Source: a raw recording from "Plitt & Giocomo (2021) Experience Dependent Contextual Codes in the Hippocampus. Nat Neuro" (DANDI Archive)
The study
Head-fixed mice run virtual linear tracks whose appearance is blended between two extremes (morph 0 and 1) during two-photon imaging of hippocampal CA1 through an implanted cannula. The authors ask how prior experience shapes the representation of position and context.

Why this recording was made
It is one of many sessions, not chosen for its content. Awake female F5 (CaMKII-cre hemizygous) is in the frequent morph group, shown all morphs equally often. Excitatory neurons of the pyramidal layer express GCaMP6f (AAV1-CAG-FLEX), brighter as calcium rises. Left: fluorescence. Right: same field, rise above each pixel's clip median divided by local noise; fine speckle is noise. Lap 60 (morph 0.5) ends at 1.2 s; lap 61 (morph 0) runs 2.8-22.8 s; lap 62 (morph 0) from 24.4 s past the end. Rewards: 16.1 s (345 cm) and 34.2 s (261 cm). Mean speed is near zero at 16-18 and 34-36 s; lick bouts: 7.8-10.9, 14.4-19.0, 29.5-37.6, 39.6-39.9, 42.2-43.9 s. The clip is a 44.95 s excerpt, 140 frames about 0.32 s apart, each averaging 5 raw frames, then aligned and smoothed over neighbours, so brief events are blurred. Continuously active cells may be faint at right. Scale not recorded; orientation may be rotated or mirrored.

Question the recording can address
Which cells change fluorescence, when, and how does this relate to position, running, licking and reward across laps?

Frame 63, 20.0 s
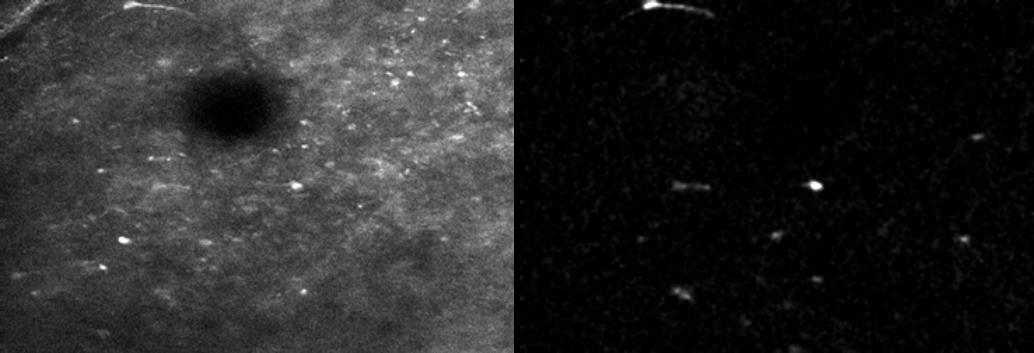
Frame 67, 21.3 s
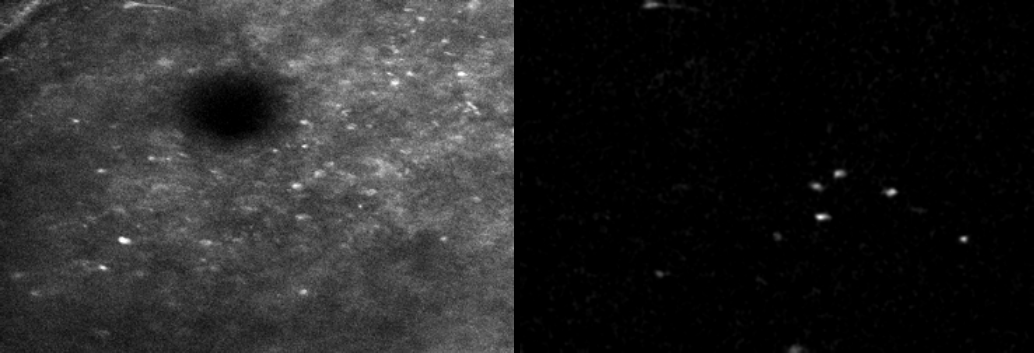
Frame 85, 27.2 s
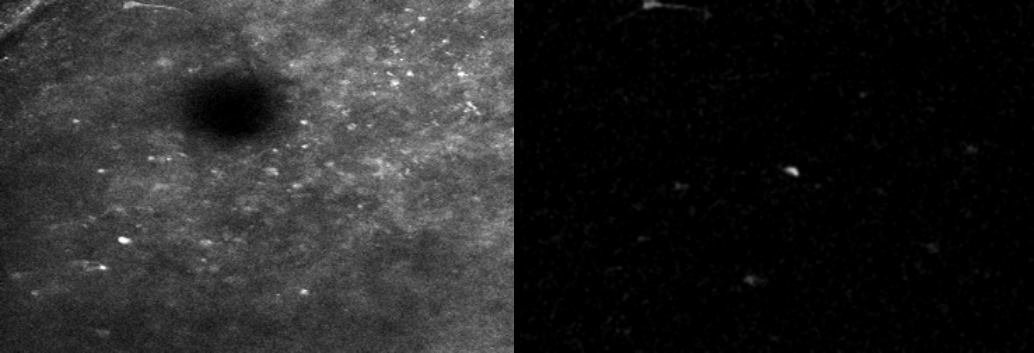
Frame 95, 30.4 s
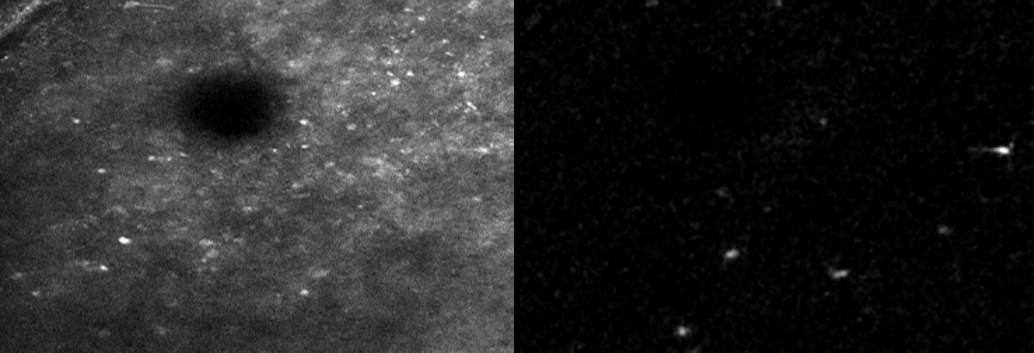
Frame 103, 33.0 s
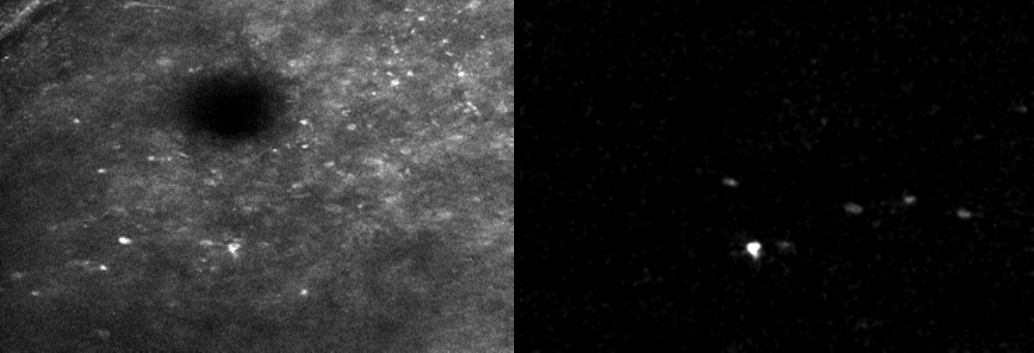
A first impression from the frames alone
At both reward stops the same small ensemble goes quiet and then resumes, with position almost unchanged. Seen: the lap 61 pair is up at 16.5 s, almost gone at 17.8 s and up again at 19.1 s. The lap 62 trio is up at 34.6 s, nearly gone at 35.9-36.2 s and back at 37.2 s. Different cells did this at each stop, yet in each case the cells that paused were the ones that returned. The relative strengths changed: the middle partner leads before the lap 61 stop and the lower cell after it, and the fan cell returns only weakly. Known: in-field CA1 firing can fall during immobility. Inference: the network may hold a place-specific set while motor or arousal state gates its output, and the gate does not restore gains exactly. A purely reward-driven cell would not be expected to fire on both sides of the stop.

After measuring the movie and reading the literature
Some memory cells pause, then refire, at stops
When this mouse halted for a reward, five hippocampal cells dimmed and brightened again within a few seconds, but most dimmed cells did not return, four of the five were silent at the same place on the other lap, and the cause of the pause was not tested.

The main claim, that a place-specific set is held while motor or arousal state gates its output, is not supported. Its place-specific part came out against: four of the five named cells do not fire when the mouse passes the same place on the other lap, same nominal morph. There was one such pass per cell. The gate could not be tested: there is no arousal signal and no fine speed trace.

What is seen is real. All five cells dim and brighten again, for example 68/4/63 grey levels in the lower cell and 84/2/70 in the far-edge neighbour. Steady spots beside them stay level. Averaging could blur the timing but not create two peaks three seconds apart. Part of the fall is sensor decay; the return needs fresh firing.

The description needs narrowing. The lower cell fires at both stops, so the sets were not wholly different. Two cells peak during the first stop. Only three of eight and three of nine dimmed ROIs return, or one of four and three of eight after merging. In seven of eight stops the late-stop pattern resembles the post-stop one more than the pre-stop pattern does, which is not what a silent, then restored, set predicts.

Elsewhere the result is mixed. One of six stops in five other movies shows a clear excess: R4 paused before reward and licking, and seven of thirteen dimmed ROIs returned while 44 steady spots stayed level. The other five stops give 18% against 10%, not reliable. A position-matched comparison could not be run; in F2, slow windows around a second reward correlate as well as its tested stop with few returns. Pattern overlap may therefore only reflect staying near one place.

The best account, at about 45%, is ordinary: CA1 fires less in stillness, and some cells with mixed place and stop tuning fire again as activity resumes. PMC13400744 reports reduced in-field firing in immobility and unequal recovery with activation. Stop or reward responses (30%) and chance pairs (20%) remain open. The lower cell follows the rewarded stop at 345 and 261 cm, as reward-relative cells do in PMC12229899, and it fires on both sides of the first stop. The first reader's argument against reward-driven cells therefore does not hold.

A cell marking both arrival and departure would be less familiar, but only one of three cells active at both stops does this. The source paper could not be read. What is new is a small example, not a mechanism.

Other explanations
A. Responses to the stop or reward event itself, on arrival and on departure or end of consumption (about 30%). For: #27 at 345 and 261 cm but not on passing 237-285 cm (lap 61) or 323-354 cm (lap 62); #36 also silent on that pass. Against: R4's stop was unrewarded; in F1, the 2 cells that fire only at stops and at both stops fire once each time.
B. Chance pairs of transients in sparse, variable cells (about 20%). For: 5 rewarded stops elsewhere are near null; 1/4 at stop 1 after merging. Against: 1/124 window-counts in slow non-stop stretches of this movie (overlapping windows); R4.
C. Motion, focus or neuropil (<5%). For: the image correlation falls and one region shifts about 0.3 px as R4 resumes running, and axial motion cannot be excluded for every cell. Against: steady spots level in both movies, other cells active in the stop.
D. Sensor decay: part of each slow fall is GCaMP decay, so firing ended before the trough; the return needs new firing.
E. Awake replay as the lap 62 return at 260 cm: untestable without LFP or fast frames.

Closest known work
Nearest opened: PMC13400744 (Sartorato et al. 2026), passages. CA1 place cells of head-fixed mice held still in-field fire less than in running (12.90 to 3.82 Hz), keep location, and rise about 1.7-fold on activation, driven by a subset. Same: reduced output in stillness, unequal gains. Differs: silicon probes, imposed stops, arousal measured. Left as new: only a calcium-imaging example of pause and return around voluntary stops in 5 cells of one mouse, plus R4.
PMC12229899 (Sosa et al. 2025), opened, passages: cells whose firing follows reward when it moves. Same: #27 follows the rewarded stop. Differs: no pause-and-return within a stop in the passages read.
PMC9076532, opened, passages: place codes change with engagement across trials, not within a stop.
PMC6850773, opened, passages: interneurons; cites locomotion- and immobility-linked classes, a possible mechanism only.
Gauthier & Tank 2018 (PMC7023678): not available; dedicated reward cells, from memory and a citation.

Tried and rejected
Motion, in this movie and in R4: not the cause by registration and steady spots. Double-peak trough counting: stop windows ranked only 0.37-0.93 among same-clip windows, no support. First pooled test (26.5% v 7%; 23.6% v 8.1% without this movie) weakened after merging: 26% v 8% for all 8 stops, but 18% v 10%, p=0.09, without this movie and R4. These p values resample overlapping windows and are too optimistic. Position-matched comparison: could not be run properly. Following cells to F5's second movie: different field by eye. Stop- and run-aligned tests over the whole session: not possible from a 45 s excerpt. PROCESSING: five-frame averaging and 1-2-1 smoothing cannot make two peaks 3 s apart but blur onsets by about 0.5 s and can hide brief firing in the trough; measurements used the left panel, not the median-divided right one; display clipping was not checked per cell.

